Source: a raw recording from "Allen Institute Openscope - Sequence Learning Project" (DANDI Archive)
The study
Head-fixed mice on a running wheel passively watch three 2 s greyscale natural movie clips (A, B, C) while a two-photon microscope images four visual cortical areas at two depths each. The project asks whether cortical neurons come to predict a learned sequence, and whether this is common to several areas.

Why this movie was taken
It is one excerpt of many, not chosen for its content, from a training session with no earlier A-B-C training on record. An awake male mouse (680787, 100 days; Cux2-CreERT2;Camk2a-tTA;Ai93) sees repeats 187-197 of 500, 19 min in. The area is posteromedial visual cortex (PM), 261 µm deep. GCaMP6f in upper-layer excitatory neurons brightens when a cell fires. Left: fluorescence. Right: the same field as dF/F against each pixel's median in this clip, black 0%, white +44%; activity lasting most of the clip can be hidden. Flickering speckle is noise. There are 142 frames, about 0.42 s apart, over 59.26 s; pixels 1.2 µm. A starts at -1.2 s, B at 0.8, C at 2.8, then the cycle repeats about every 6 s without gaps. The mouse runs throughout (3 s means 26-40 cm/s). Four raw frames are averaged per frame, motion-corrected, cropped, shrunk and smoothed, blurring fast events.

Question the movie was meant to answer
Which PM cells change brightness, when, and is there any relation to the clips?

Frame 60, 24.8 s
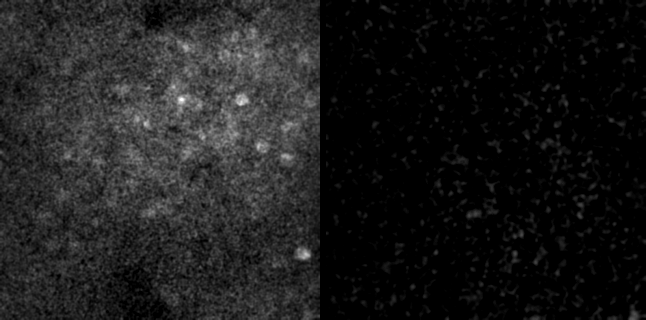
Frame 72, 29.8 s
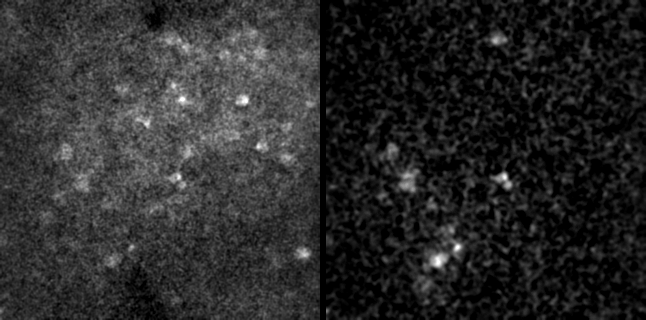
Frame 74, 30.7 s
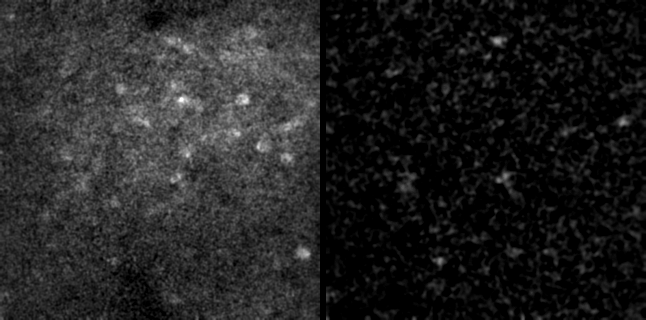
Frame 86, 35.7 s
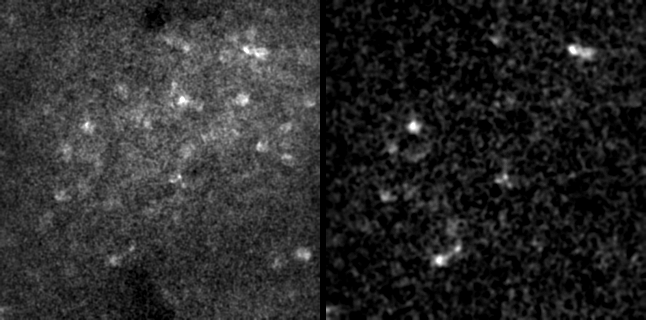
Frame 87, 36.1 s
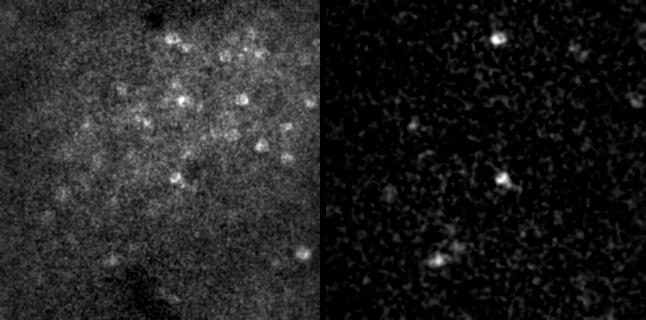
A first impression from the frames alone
Several cells weaken or drop out over roughly the same middle cycles and then return, suggesting slow gating of clip responses. The pair neuron fires until 17.7 s, gives no strong event for about 20 s, then fires at 39.1, 45.0 and 47.5 s. The far-flank cell marks the first four Cs, gives no strong response in the next three (about 27, 33 and 39 s), then returns in the last three. The lower group cell is clear at 7-10, 15 and 22 s, at most modest through the middle cycles, and clear again at 50-52 s. Meanwhile the lower-edge cell and the two cells by the lower dark gap are active at about 30-36 s. Skipped responses may therefore come in blocks lasting tens of seconds rather than as independent failures. Slow arousal, neuromodulation or a network state could do this; the overlap is loose and was picked out afterwards.

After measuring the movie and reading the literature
Overlapping lapses in three cells look coincidental
One brain cell that responds to clip C really does go almost silent for three showings in a row and then recover, but the two other cells named with it do not follow the same time course in this movie, and about half of the clip-responding cells stay active in the supposed silent period.

The claim is that three posteromedial visual neurons weaken over the same middle cycles and then recover, as if a slow state gated their clip responses. The deciding tests, all 500 repeats with pupil, gaze and axial position, cannot be run here, so no cause is tested.

One of the three is a good example. The far-flank cell answers clip C about half a second after onset in cycles 1-4, is near baseline for three Cs, and answers the last three. Faint transients with its footprint show it is weakened rather than lost. The other two fit less well. The pair neuron was nearly silent from 6 s, and its gap is unremarkable for seven random events (26%). The lower group cell starts late, declines step by step and misses the final C. They return at 39, 45 and 50 s. In this movie the trio's slow activity does not co-vary (mean r 0.00, p 0.44).

Nor is a field-wide gate visible. Of 21 clip-locked cells, 11 respond at least once in the supposed off cycles. With shuffles keeping each cell's own blocks, the off-in-the-middle pattern has p 0.039 with the nominated cells and p 0.23 without. A gate on half the locked cells would nearly always be caught; one on a fifth often missed.

Some measurements lean the other way. At a low threshold 5 of 21 locked cells are silent in exactly cycles 5-7, against 1.6 expected (p 0.011), fading to 2 against 0.9 at a high one. Block clustering is significant before slow-baseline removal, not after. Most strikingly, in two later sessions of the same field the trio did co-vary (p 0.001, 0.040 without its peak cycle; and p 0.042 with near-noise signals). Weak shared fluctuation also exists in the other movies. A small gated subset therefore stays possible, at about 18%.

Lateral shift, image similarity and sharpness are steady, and three of four bright cells hold their brightness; one is brighter mid-movie. Averaging and median-based dF/F could hide weak events but not create the flank cell's block. The short excerpt makes chance overlap easy.

The same cells kept their clip timing two days later (r 0.67-0.79), while pairwise slow correlations across the field were not kept. The best reading is unreliable but well-timed movie responses with slow changes particular to each cell, picked out afterwards. Variable-gain movie episodes (PMC8397750) and slow heterogeneous rate changes (PMC6458908) are published. What remains is one PM cell's three-cycle lapse.

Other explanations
1. Shared slow gate on a small subset including these cells: about 18%. For: the flank cell's 4-3-3 block, the excess of cells silent in cycles 5-7 at a low threshold, and co-variation of the trio in two other sessions. Against: trio r 0.00 here, returns spread over 11 s, 11 of 21 locked cells active in the gap, excess fading at higher threshold, steady running. A gate on the whole field: about 2%.
2. Axial drift: about 3%. Against: stable image similarity, sharpness and three of four bright cells; flank cell faintly visible in the gap. For: one bright cell (262,147) is brighter in the middle, and slow baselines carry part of the lag-1 signal. No z-stack, so not strictly measured.
3. Private slow on/off state in single cells: part of the best explanation; fits the flank cell. Gaps of three or more cycles flanked by responses: 8 of 21 locked cells vs 6.5 expected, p 0.31, so no clear excess.
4. Bleaching, saturation, scaling, splices or processing: under 2%. Raw-panel traces agree with the dF/F panel and recovery excludes bleaching. Four-frame averaging and per-pixel median dF/F can blur or hide weak events, but not make a 4-3-3 block in the left-panel signal. The one-minute excerpt, by contrast, makes chance overlaps of nine cycles easy.
5. Gaze or pupil changing what the flank cell sees: untested, could alone explain one cell.

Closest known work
Nearest: PMC8397750 (Xia 2021; opened, passages read): mouse V1 responses to repeated natural movies are sparse, precisely timed, stochastic episodes with variable gain, differing between episodes of one cell. Same: stable timing, variable strength. Differs: V1, mainly week-to-week, not tens of seconds in PM.
PMC6458908 (Okun 2019; opened, passages read): single neurons change rate over tens of seconds to minutes, heterogeneously, some against the population; slow change tracks pupil. Differs: frontal cortex, spontaneous spiking.
PMC9481246 (opened, passages read): behavioural state changes movie-response similarity within and between blocks. Differs: population similarity, no single-cell lapse.
PMC8397766 (opened, passages read): trial variability and drift of V1 movie responses. Differs: weeks.
PMC4534383 (opened, passages read): shared gain and offset in V1, the precedent for the proposed gate.
Left as new: at most one PM cell's three-cycle lapse in one movie, a small example rather than a finding.

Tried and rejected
Lag-1 clustering looked significant (p 0.001) but weakened to p 0.12/0.076 after slow-baseline removal, neighbouring ROIs merged in both versions, and was absent in three other fixed-order movies. The template score looked significant in shuffles but not without the three cells that inspired it. 'Flank cell out of focus' was made unlikely by its faint matching transients. An excess of cells silent in cycles 5-7 depends on threshold (p 0.011, 0.067, 0.23). A fixed co-fluctuating trio is not rejected for the other sessions but is not seen here. p values are uncorrected for the many statistics tried. Not available: full 500 repeats, pupil, axial drift data.

